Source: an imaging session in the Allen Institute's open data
# When the mouse rests, visual cortex answers weakly and in beats

One neuron in the lateral visual area of this mouse was almost silent for the first half hour of a visual task. It produced three calcium transients, the brief brightenings that mark a burst of spikes. Then the mouse gave up and sat still while the pictures went on flashing. The cell now produced 197 transients in 13 minutes, often in the blank gap between pictures. It paused whenever the mouse stirred, and it all but stopped when the flashes ended.

That cell is the clearest sign of a change in the whole circuit. At rest, the neurons that had been reporting the pictures lost two thirds of their response, and the smooth response of the surrounding tissue broke into separate beats. Brief spells of movement largely reversed both effects. The working circuit had its own surprises: few cells responded clearly to the pictures, and many of their responses, especially in primary visual cortex, hinged on small shifts of the eye.

## The circuit and the experiment

Excitatory neurons in layer 2/3 of visual cortex carry much of the traffic from one visual area to the next. Here 220 of them were imaged together, 171 to 179 µm deep, using the calcium indicator GCaMP6f. There were 112 in primary visual cortex (V1), 41 in the lateromedial area (LM), 38 in the anterolateral area (AL) and 29 in the anteromedial area (AM). LM is closely coupled to V1, and AL and AM are usually placed further along the pathway. The microscope also recorded the neuropil, the mesh of axons and dendrites between cell bodies, whose glow pools the activity of many neurons. Responses are given as percentage rises in fluorescence, with the neuropil's contribution removed from the cells.

The mouse, a four-month-old female, was head-fixed on a running wheel. A natural picture flashed for 0.25 s every 0.75 s and repeated until another of eight pictures replaced it. Licking after a change earned water. About 4% of flashes were omitted. She knew these pictures from 11 earlier sessions. Grey screen came before and after the hour of task, and ten repeats of a 30-second film closed the session.

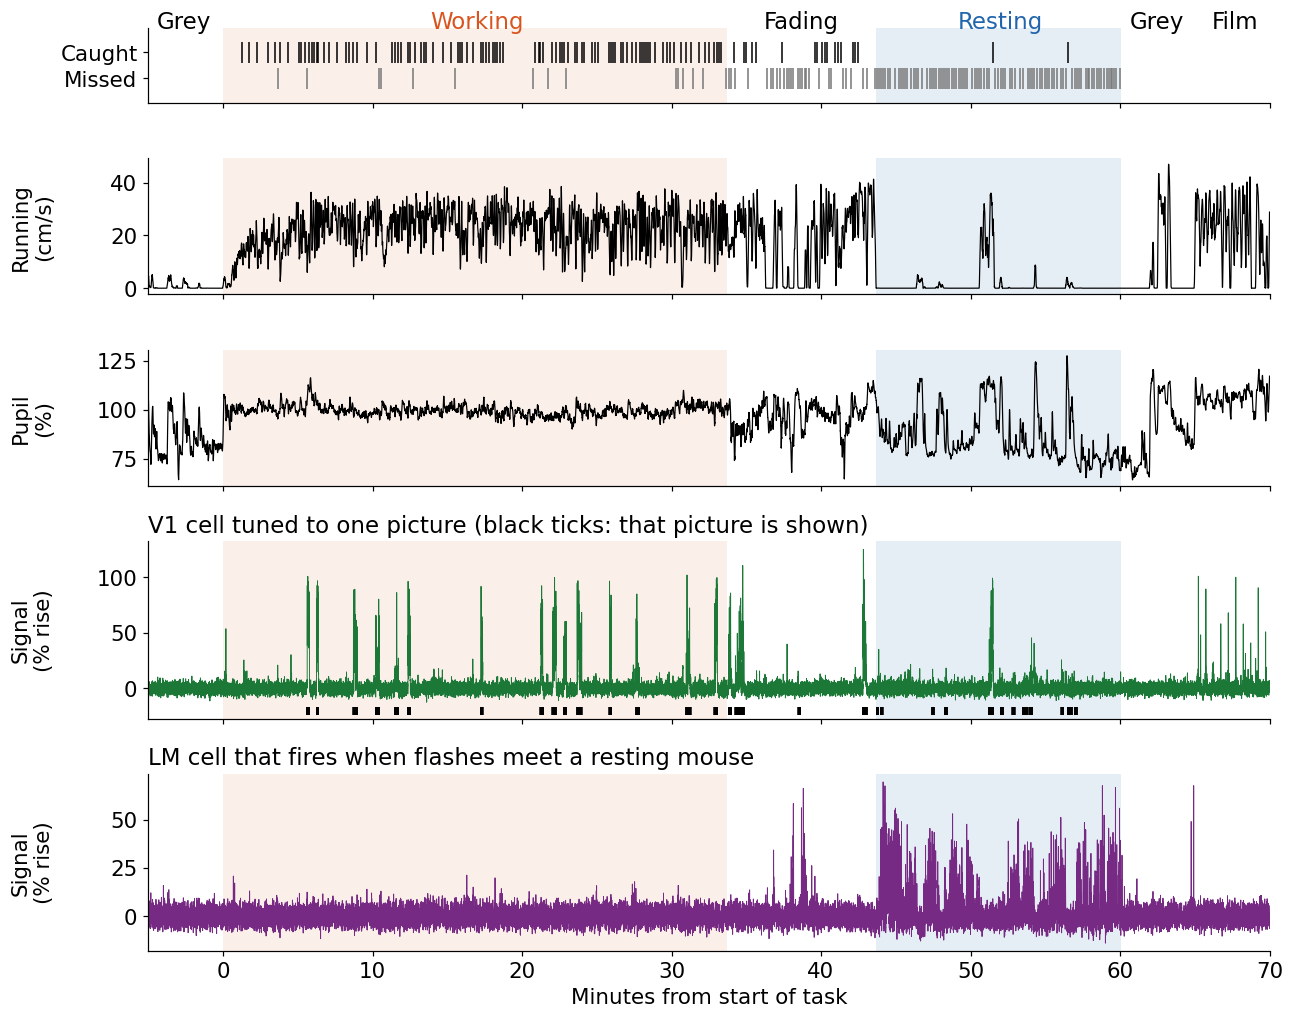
For 34 minutes the mouse worked. She ran at an average of 22 cm/s and caught 98 of 113 changes, typically within 0.33 s. She was also impulsive, licking at about 15% of repeated flashes. After ten minutes of fading effort she rested for the last 16 minutes and caught 2 of 94 changes. Her pupil narrowed by a fifth and the visible eye shrank to about half its area, so she may at times have been dozing. Six brief stirrings interrupted this rest. The green trace shows a V1 cell losing its response, then regaining it during the one sustained run. The purple trace is the LM cell described above.

## Rest removes two thirds of the picture response

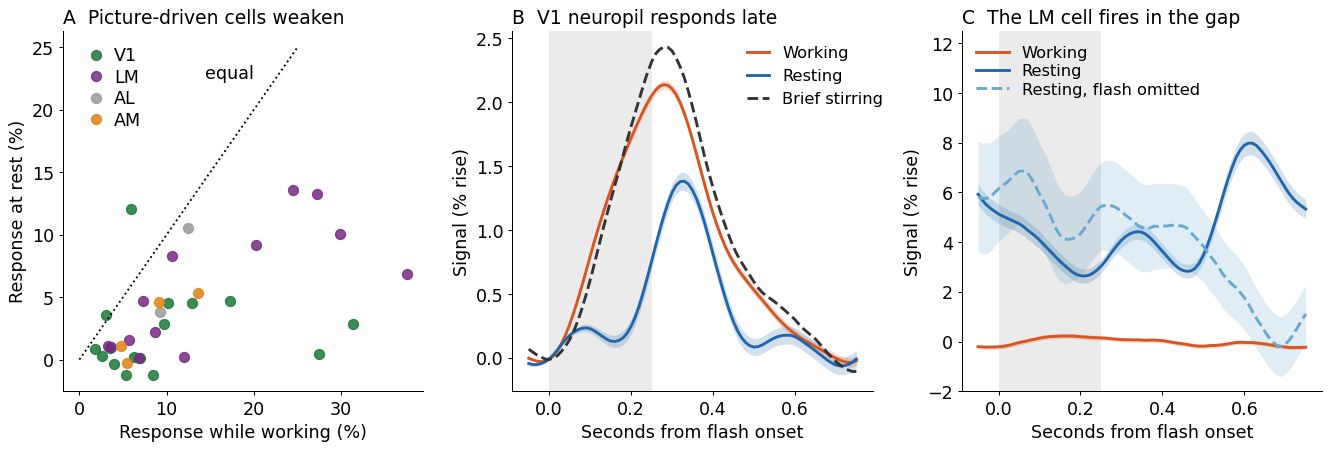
While the mouse worked, 35 cells responded reliably to at least one picture. At rest, 33 of these picture-driven cells weakened, and their summed response fell to 32% of its working size (panel A; 95% interval 28 to 38%). V1 cells kept about a fifth and LM cells 37%, a difference too uncertain to rank the areas. On held-out flashes, the population identified the picture about 70% of the time during work and 42% at rest, against 12.5% by chance.

The cells had not simply tired or faded. They responded at full strength when the mouse ran during the ten minutes before she quit, and the stirrings within the rest brought them back to 77%. Nor is the drooping eyelid a sufficient cause. The eye was about as narrow during those stirrings, and responses had already fallen to 41% in earlier spells of stillness with the eye wide open. Gaze shifted at rest, but at similar eye positions the resting response was still only about a third of the working one.

Stopping the wheel had a smaller effect: short pauses during work cost the cells about a fifth of their response. The large loss came with prolonged stillness. It was not universal, since one V1 cell doubled its response and a few others qualified as picture-driven only at rest.

Other work shows that locomotion raises the gain of visual cortex, partly through VIP interneurons, which inhibit other inhibitory cells (Fu and colleagues, 2014). Withdrawal of that support is a likely contributor. Movement, arousal and motivation declined together in this mouse, so their shares cannot be separated.

## The resting neuropil response breaks into three beats

A simple loss of gain would shrink the response and leave its shape alone. The cells that answered a picture's onset did roughly that, reaching half their peak at about 0.1 s in both states. The neuropil did something else (panel B, where grey marks the flash). During work, V1 neuropil rose in one smooth wave, reaching half its peak 0.13 s after the picture appeared. At rest it took 0.25 s. The signal at 0.2 s fell to 15% of its working value, whereas the signal at 0.34 s kept 75%. Rest mainly removed the activity that builds while the picture is on the screen.

The slower rise appeared for all eight pictures in V1. It also appeared in LM, AL and AM, although the small AM response lost none of its height. During stirrings, V1 neuropil recovered its single wave and its speed, reaching half its peak at 0.15 s. The earlier spells of stillness with the eye wide open slowed it only to 0.17 s, so the full effect may need a deeper rest.

What remained at rest in V1 and LM was, on average, a small peak near 0.09 s, a large one at 0.33 s and another small one near 0.58 s. The first beat was missing on the flash that followed an omission, so it may partly echo the flash before. The second comes 0.08 s after the picture vanishes and may simply be a response to that. The third comes when the screen has been blank for a third of a second.

The unusual LM cell fired most on this third beat, peaking at 0.62 s (panel C). It did so after about one resting flash in five, and for several different pictures. When a flash was omitted, its late peak disappeared, so it was echoing the last flash more than anticipating the next. Stillness alone did little: the cell gave four transients in seven motionless minutes of grey screen.

Its firing also tracked events in another area. On flashes when this LM cell fired late, the third beat in V1 neuropil measured 0.7%. On the other flashes that beat was absent. The flash-by-flash correlation was 0.37 at rest and 0.01 during work, and no other LM cell exceeded 0.19. The small average third beat therefore seems to be a larger, intermittent event shared by V1 and LM.

Beats a quarter of a second apart suggest a known rhythm. Visual stimuli can evoke 3 to 5 Hz oscillations that reduce the responsiveness of mouse V1 neurons (Einstein and colleagues, 2017). Such rhythms involve the visual thalamus (Nestvogel and McCormick, 2022), and familiar stimuli promote oscillations near 5 Hz (Gao and colleagues, 2021). My guess is that each flash pushes the resting circuit into inhibition followed by rebounds, and that this LM cell fires on the rebounds. The identification is unproven. The flash itself lasts a quarter of a second, which could set the spacing, and no reliable fourth beat appeared when the next flash was omitted.

## A few cells carry the pictures, and a film recruits others

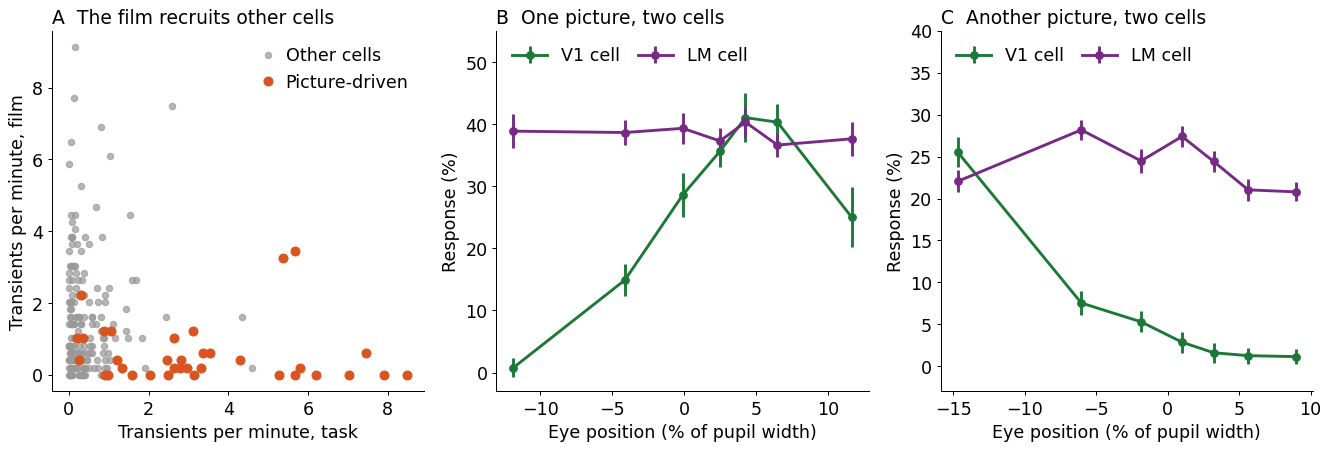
Even during work, the picture-driven cells made up only 16% of the population: 16 in V1, 13 in LM, 2 in AL and 4 in AM. Each rose reliably by at least 2.5% for some picture; lowering that bar to 1.5% gives 52 cells, and weak responses that merely mirror the neuropil go uncounted. Of the 35, 21 responded to just one picture, and 10 responded best just after their picture disappeared. These 35 identified the picture as well as the whole population did, at 73% correct. The other 185 together managed 24%.

Many of the quiet cells were nonetheless visual. The film drove 68 of the 112 V1 cells at repeatable moments, so 61% of V1 cells followed the film where 14% followed the pictures. The mean transient rate in V1 rose from 0.7 to 1.8 per minute, although the mouse ran at the same average speed in both periods. LM showed no such rise, going from 1.5 to 1.0.

Activity largely passed from one group of cells to another (panel A). The picture-driven cells dropped from 3.3 transients per minute during work to 0.6 in the film, while the others rose from 0.4 to 1.6. The groups were not exclusive, as 11 of the 35 also followed the film.

Familiar pictures are known to recruit fewer excitatory cells than new ones in this task (Garrett and colleagues, 2020). Narrow tuning could be enough here, however. A film offers motion and many more patterns than eight stills, and so more chances to match a selective cell.

AL, with almost no picture-driven cells, was not idle either. Its cells produced 1.0 transient per minute during work and 0.2 at rest. Two stayed intensely active for eight to nine seconds as the mouse broke her rest with a run. Movement, or the arousal that accompanies it, seems to have mattered more than the pictures to this patch of AL, although the patch may have viewed a different part of the scene.

## Small eye movements switch V1 cells on and off

The same picture on the screen was not always the same stimulus to V1. One V1 cell's response to its preferred picture ranged from 1% to 41%, depending on where the eye pointed (panel B). That range took a sideways shift of only about a sixth of the pupil's width. An LM cell that preferred the same picture, on the very same flashes, stayed between 37 and 40%. A second V1 cell preferred the opposite eye position (panel C), which argues against a general change in alertness.

These are especially clear examples, but sensitivity to gaze was widespread. Eye position affected 14 of the 16 picture-driven V1 cells after allowing for running, pupil size, repetition and time. It affected 8 of the 19 in the other areas, nearly all of them in LM. A typical shift, one standard deviation of eye position, changed the median V1 cell's response by 49% of its mean. In LM the median was about a quarter, but the cells were split: five of the 13 changed by a tenth or less, and six by more than a third. LM's greater tolerance is therefore only suggestive.

A likely explanation lies in the receptive field, the patch of the scene a cell sees, which was not mapped here. A small V1 field can slide off the feature that excites it. LM fields are known to be larger, and pooling V1 inputs from neighbouring positions would keep the feature in view for the steadier LM cells. Part of what looks like unreliability in the gaze-sensitive cells is thus probably a faithful report of a shifting retinal image.

## Changes stand out most in AM

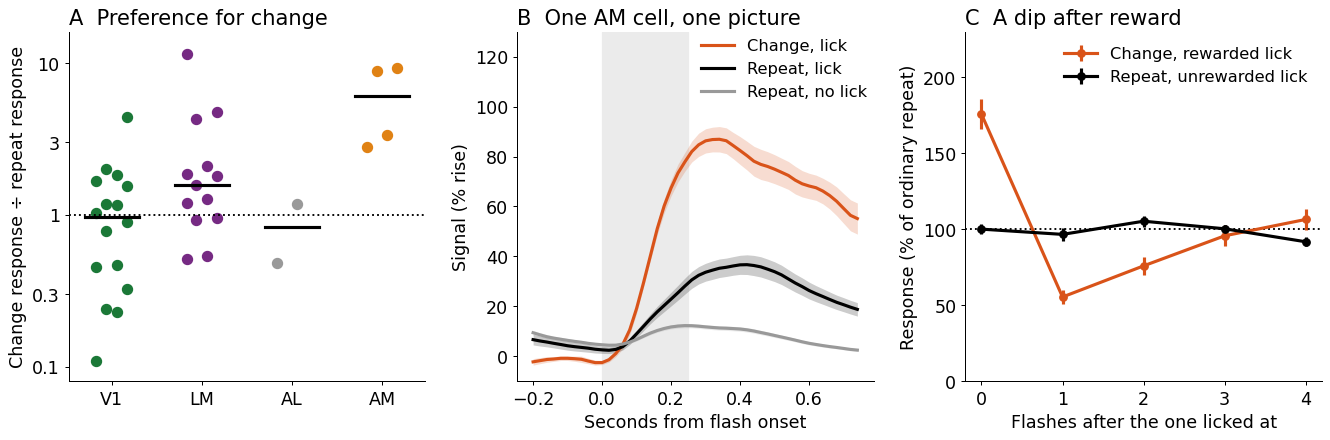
With the mouse running, the summed response of picture-driven cells to a changed picture was 1.1 times their response to a late repeat in V1, once calcium left over from the previous flash is discounted. The ratio was 2.0 in LM and about 6 in AM. V1 was divided: half its cells responded less to the change than to repeats, and its median ratio was close to 1 (panel A, black bars). V1 as a whole was not indifferent, since its neuropil rose more for changes. Nine of the 13 LM cells preferred the change, as did all four AM cells, by about three to nine times. The two AL cells did not follow this progression, and the step from V1 to LM is only suggestive across so few cells.

Adaptation that accumulates from one stage to the next would produce such a gradient. But most changes also triggered a lick, and mistaken licks show that action matters. AL neuropil rose by 0.4% for an ignored repeat, 1.1% for a repeat that drew a lick and 1.7% for a caught change. The corresponding V1 values were 1.7%, 1.8% and 2.9%. About half of AL's apparent change signal could therefore appear with no change on the screen, against about a tenth of V1's.

One AM cell combined picture and action (panel B). For its preferred picture, it peaked at 87% on a caught change, 37% on a repeat that drew a lick and 12% on an ignored repeat. The two kinds of repeat diverged within 0.25 s, before the typical mistaken lick at 0.38 s. The LM and AL cells with the strongest onset responses to that picture made no such distinction. The AM cell might help turn a picture into a decision. It might equally reflect preparation, because the mouse was already slowing before those flashes.

## Responses dip just after a reward

The flash after a rewarded change met a briefly weakened circuit (panel C). Once leftover calcium from the change is discounted, picture-driven cells gave 55% of their ordinary repeat response. V1 cells gave 26% and LM cells 65%. The population recovered to 77% on the next flash and 97% on the one after, a little over two seconds from the change. Ordinary adaptation would decline and stay low, so this dip and recovery needs another explanation.

The eye stayed open and gaze barely moved. Cells that had not been boosted by the change dipped too, which argues against fatigue. No dip was detectable after the 23 changes that the mouse missed while running, or after unrewarded licks in general.

Stopping explains part of it. When an unrewarded lick brought the mouse to a full halt, the next response was 72% of normal. The remainder went with reward and drinking. A transient wave of inhibition or a change in neuromodulation could be responsible, but neither was recorded. Much of the drop from the first to the second flash of a picture, easily read as sensory adaptation, depended here on what the mouse did in between.

## Repetition wears responses down only slowly

Beyond that dip, the effects of recent flashes were modest. After more than 20 repeats, about 15 seconds, picture-driven cells gave 81% of their response at repeats 5 to 10. One omitted flash lengthened the blank from 0.5 to 1.25 s. With leftover calcium discounted, the next response was only about 14% larger than an ordinary repeat, with increases in 22 of the 35 cells, and it was not reliably larger than the response just before the gap. The omission itself did little during work: only 6 of the 220 cells were more active then than after a flash. This fits mild adaptation, perhaps at depressed synapses, with no widespread signal of surprise among these excitatory cells.

Longer history left little trace. The response to a change did not depend detectably on whether the previous change had been rewarded. Responses in the second half of the working period were 90% of those in the first, which is not a reliable decline. In this one mouse, the large loss over the hour arrived when she stopped, and most of it lifted when she moved again.

